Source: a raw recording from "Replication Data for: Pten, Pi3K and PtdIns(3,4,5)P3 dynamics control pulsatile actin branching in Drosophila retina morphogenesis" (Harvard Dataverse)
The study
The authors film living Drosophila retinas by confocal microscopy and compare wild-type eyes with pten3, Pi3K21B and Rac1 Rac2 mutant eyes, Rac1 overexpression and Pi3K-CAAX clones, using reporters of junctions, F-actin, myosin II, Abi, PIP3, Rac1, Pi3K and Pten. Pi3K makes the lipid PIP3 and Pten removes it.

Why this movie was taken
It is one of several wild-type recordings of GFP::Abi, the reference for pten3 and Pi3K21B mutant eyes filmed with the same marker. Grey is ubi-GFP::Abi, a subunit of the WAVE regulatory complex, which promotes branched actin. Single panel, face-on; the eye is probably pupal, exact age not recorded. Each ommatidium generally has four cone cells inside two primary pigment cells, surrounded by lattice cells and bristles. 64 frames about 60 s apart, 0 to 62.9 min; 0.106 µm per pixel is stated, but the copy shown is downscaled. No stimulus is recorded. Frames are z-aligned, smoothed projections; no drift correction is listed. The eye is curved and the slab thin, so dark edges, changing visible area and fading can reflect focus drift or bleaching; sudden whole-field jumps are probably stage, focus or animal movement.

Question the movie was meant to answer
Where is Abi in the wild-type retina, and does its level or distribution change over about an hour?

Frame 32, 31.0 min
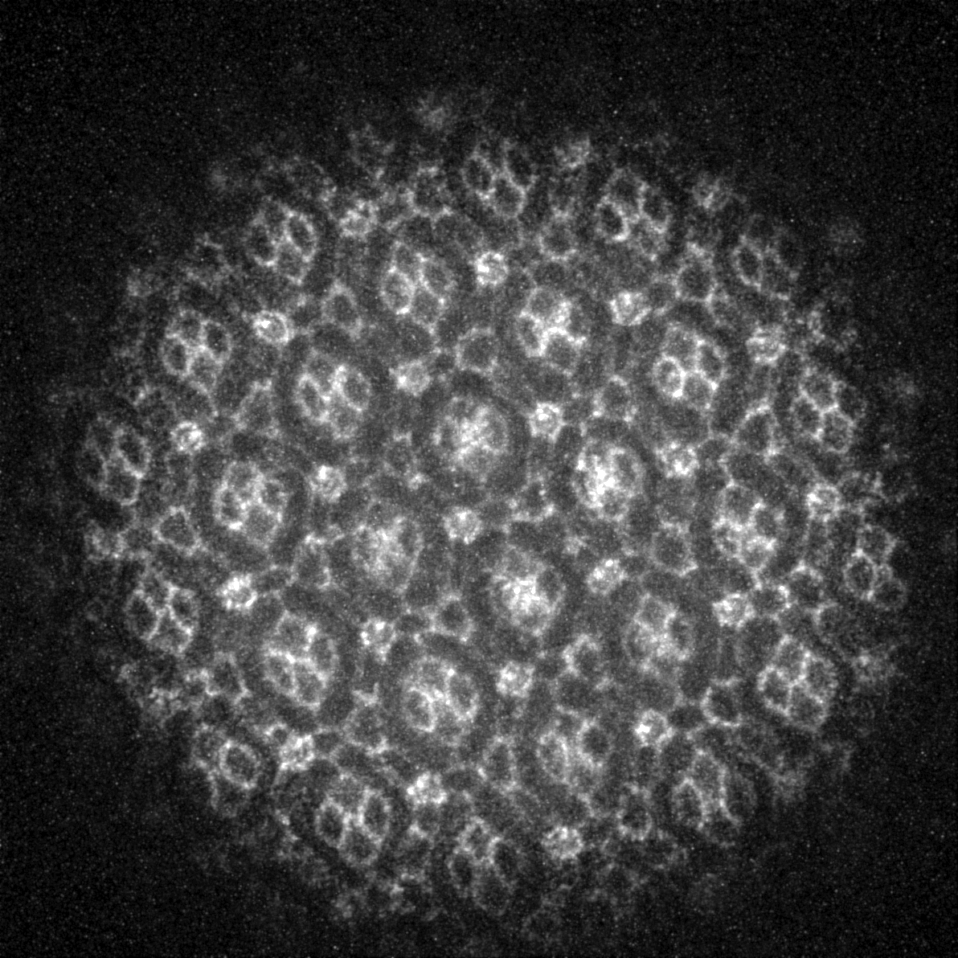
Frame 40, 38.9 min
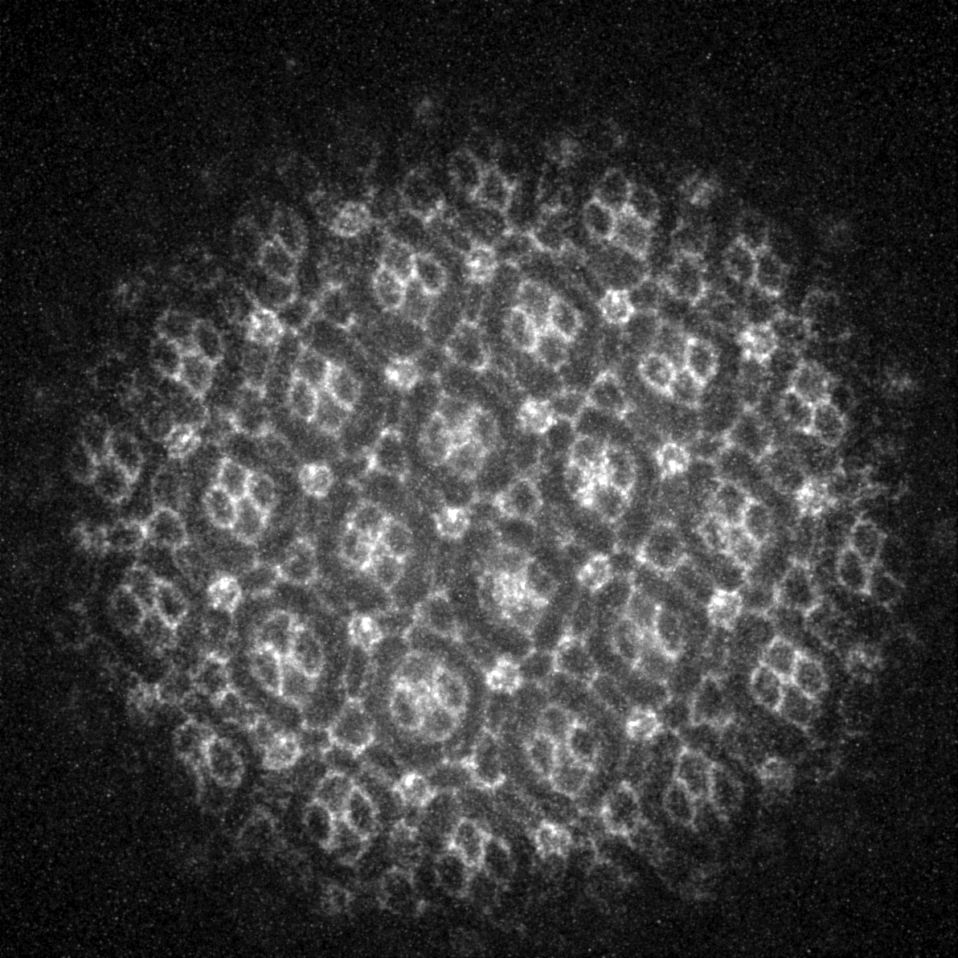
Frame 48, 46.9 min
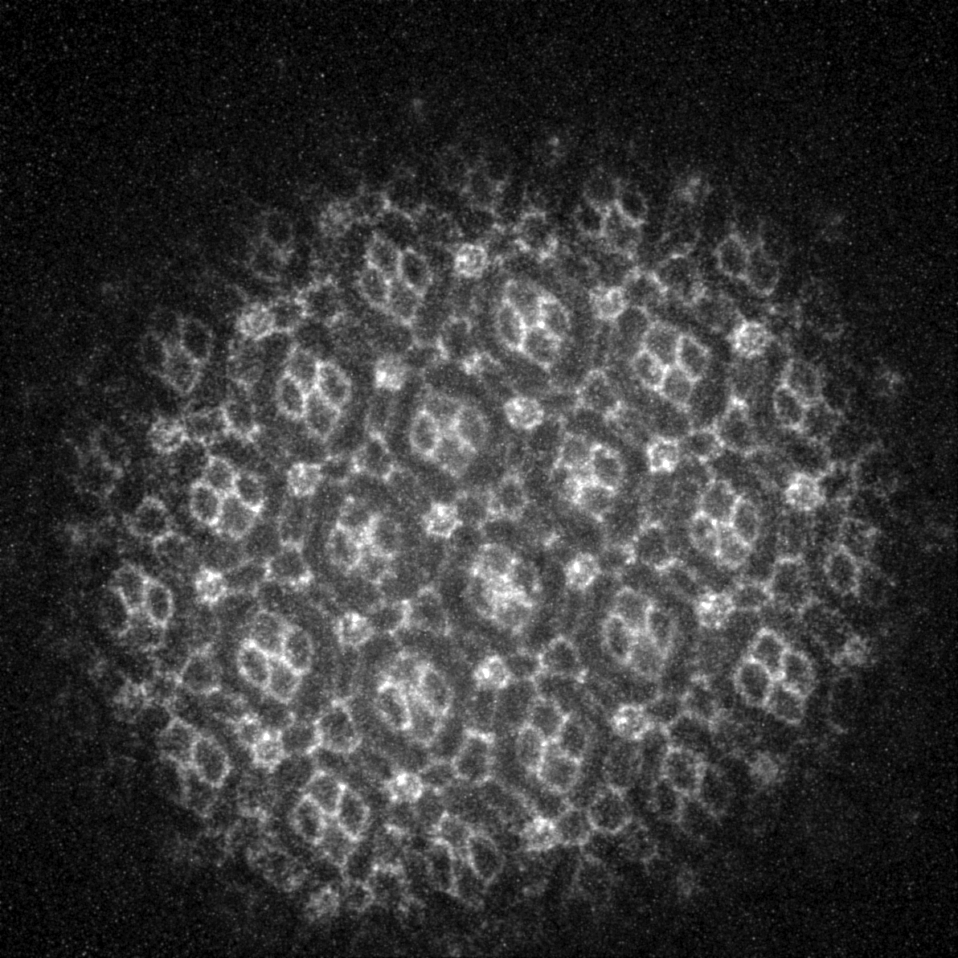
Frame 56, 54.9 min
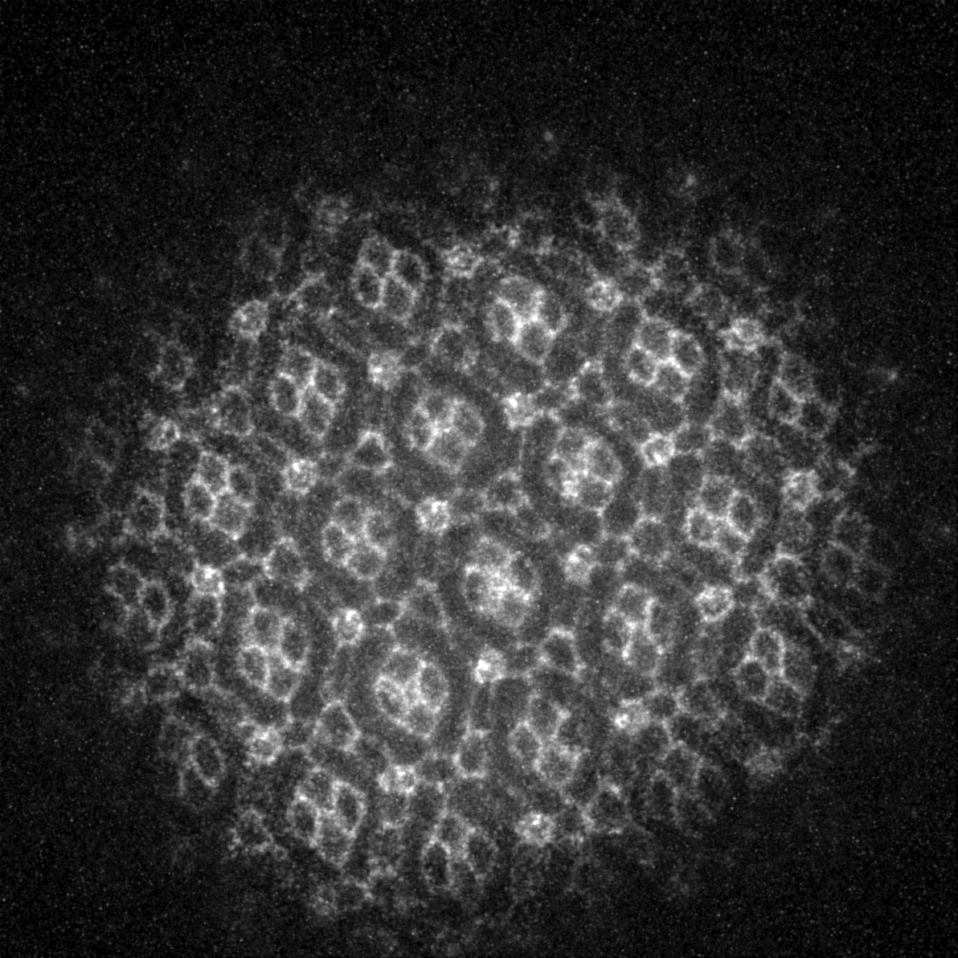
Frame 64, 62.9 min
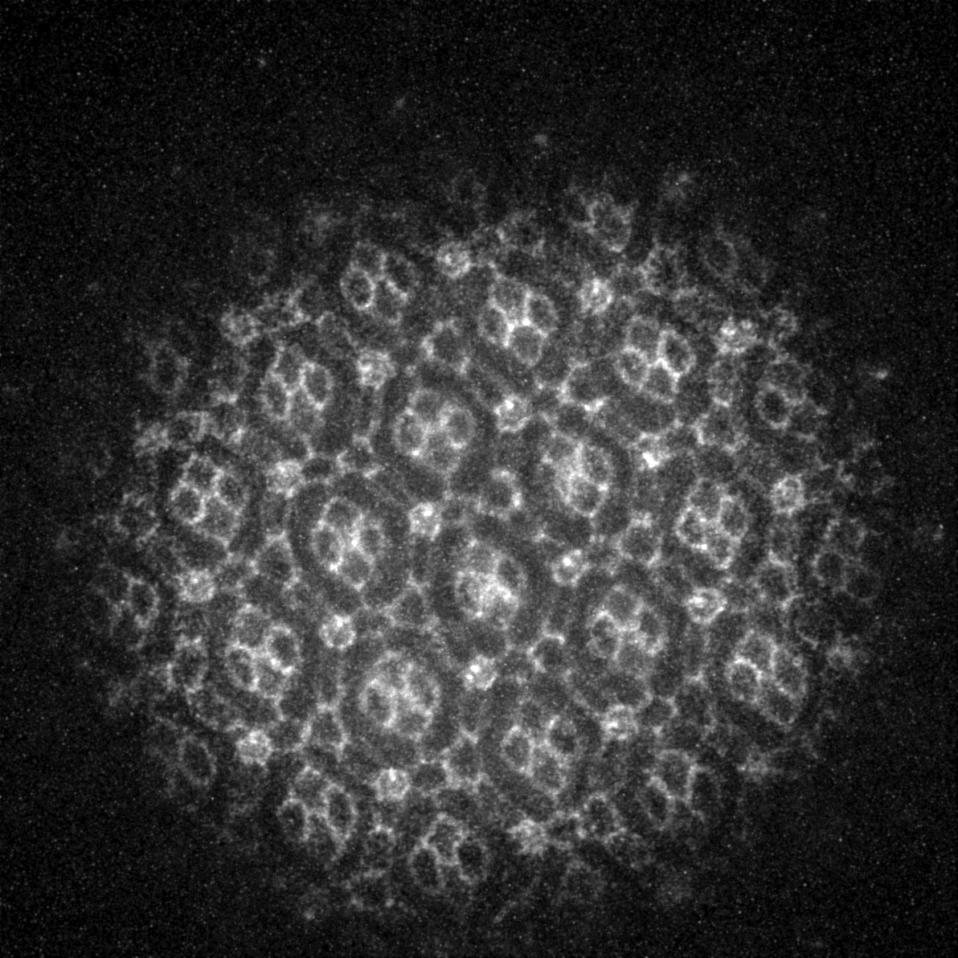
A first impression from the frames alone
One corner cell recruits Abi twice, about a quarter of an hour apart. Frames and notes: Abi on this cell's border rises at about 39 min, peaks at 40 to 42 min near 1.5 times its start, and is down by about 46 min. It rises again from 54 to about 58 min as an arc on one side. The adjacent bristle group and cone cells show no such pulse at 40 to 42 min, which argues against a shared focus change. Inference: the cell may alternate between WAVE-driven expansion and myosin-driven contraction, with a refractory interval. The second pulse covers only part of the border, so recruitment may be set contact by contact rather than cell-wide. Two events in one cell cannot establish a period.

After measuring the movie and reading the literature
Actin-regulator pulses occur contact by contact
In the developing fly eye, the actin regulator Abi brightened for minutes at one contact of a corner cell and later at a different contact, and 14 of the 16 corner cells counted in this movie showed pulses of this kind.

Not shown: that these pulses push the border outward, that they alternate with myosin, or that they depend on Pi3K or Pten. Myosin and a membrane marker were not imaged, and mutant eyes were not measured. Pulses were also not specific to lattice-lattice contacts: sectors facing primary cells gave 36 of 48 against 34 of 48 at a relative threshold, with a fainter outline and possible spill.

The reader saw one bristle-free corner cell brighten twice with GFP::Abi. The brightening is real. In the best-matching cell the left contact rose from about 1.4 to 2.0 times its surround in frames 38-49 and returned to 1.37; the top contact then rose from 1.6 to 2.1 in frames 55-58, with the left still low. Raw values and ratios to the cell's other contacts agree. Over the whole border each rise is only 10-15%.

Measured by contact, the two pulses lie on different contacts, and the left one had pulsed before near frame 22. So the quarter-hour gap is not a refractory interval of one contact. The reader's remark that recruitment may be contact by contact is the part that holds.

The cell is ordinary. In this movie 14 of 16 corner cells had a strong pulse and 9 of 16 on two or more contacts; movies 3 and 4, both wild type, gave 16 of 16 and 10 of 15. Pulses exceeded frame-shuffled data in all three (30 against 5.0, 28 against 5.5, 16 against 1.1). Cone cells, with matched noise, gave 1 in 42 sectors.

Could the projection make this? Focus change would be expected to affect a cell's contacts and neighbours together. Adjacent bristles and cone cells changed by -3 to +6% while the contact rose 39%, though three references correlated 0.48-0.57 with it. Averaging was used for outlines only; intensities came from single frames. A small focus share cannot be excluded without the stacks.

This is known biology. The record's title names pulsatile actin branching here, and PMC9209458, opened, summarises the 2018 fly-eye work as pulsatile extension and counterbalancing contraction of each contact. Neither primary paper was readable.

One weak lead: same-cell contacts were anticorrelated in 14 of 16 and 11 of 16 cells, but in only 6 of 15 in movie 4. It was found post hoc and needs contact-resolved traces with membrane and myosin reporters.

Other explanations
Focus, curvature or projection effects: 0.08. For: thin slab, curved eye, three references with r 0.48-0.57 to the left contact, primary-facing sectors pulsing too. A corner cell moving in depth alone could mimic a whole-cell rise. Against: pulse at one contact while the cell's other contacts do not rise, few-percent change in neighbours, cone sectors 1 of 42, no cross-cell synchrony. Raw stacks are needed to close this.

Noise or picking one cell: 0.03. Against: shuffling, fixed discs, 14 of 16 cells. Cell 218 is not exceptional: 0.63 and 0.47 within a range of 0.41-0.76 among 30 pulses.

Outline-fitting effect: 0.05 for the pulses of cell 218 (fixed discs agree), higher for primary-facing sectors.

Density change from contact shortening: about 0.1 as a contributor. Arc width does not fall with Abi, but no membrane reference exists.

Cell-wide oscillator with fixed refractory time: 0.05. Against: different contacts, gaps of 2 to 34 min between different contacts, zero or negative same-cell correlation.

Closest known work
Nearest opened: PMC9209458. Its introduction, citing Del Signore, Cilla and Hatini 2018 (WAVE regulatory complex and branched F-actin, Drosophila eye), says that pulsatile extension by protrusive branched actin and counterbalancing actomyosin shortening of each cell-cell contact control cell shape. Same: tissue, branched actin, pulses per contact, alternation with contraction. Differs: a one-sentence summary, no pair of Abi pulses in one cell. The 2018 paper was not found or opened. Left as new: only a possible weak antagonism among contacts of one cell.

PMC5738342 (opened): WAVE/Arp2/3-driven intermittent lamellipodia at endothelial junctions; same kind of local transient event, different tissue and markers.

PMC2895643 (opened): pupal eye patterning; undirected jostling in live imaging, no Abi pulses in the passages read.

PMC10173786 (opened; search terms gave no match): MDCK junctional protrusions, known from its abstract.

PMC7815704 (not opened): review of the endothelial protrusions.

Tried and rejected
Cell 274 as the reader's cell: peaks near frames 46-47 and 53-54, also on different contacts, a poorer fit. A fixed period of 20-24 min: five same-contact intervals, autocorrelation 0.04-0.06. Pulse threshold 0.2: shuffled data gave 60 against 98, so raised to 0.4. Abi leading whole-cell area: none at lag 0, no clear positive lag. Primary-facing sectors as a negative control: failed, they pulse as often at a relative threshold (18 at the absolute threshold). Sharing of pulses by a whole cell: zero or negative correlation. Mutants: not measured, as the lattice is irregular without matching corner cells and brightness is not comparable. Of 19 tracked main-movie cells, 3 were excluded by brightness and size criteria; outlines in movies 3 and 4 were imperfect on the right side and cells lost at the field edge were excluded.

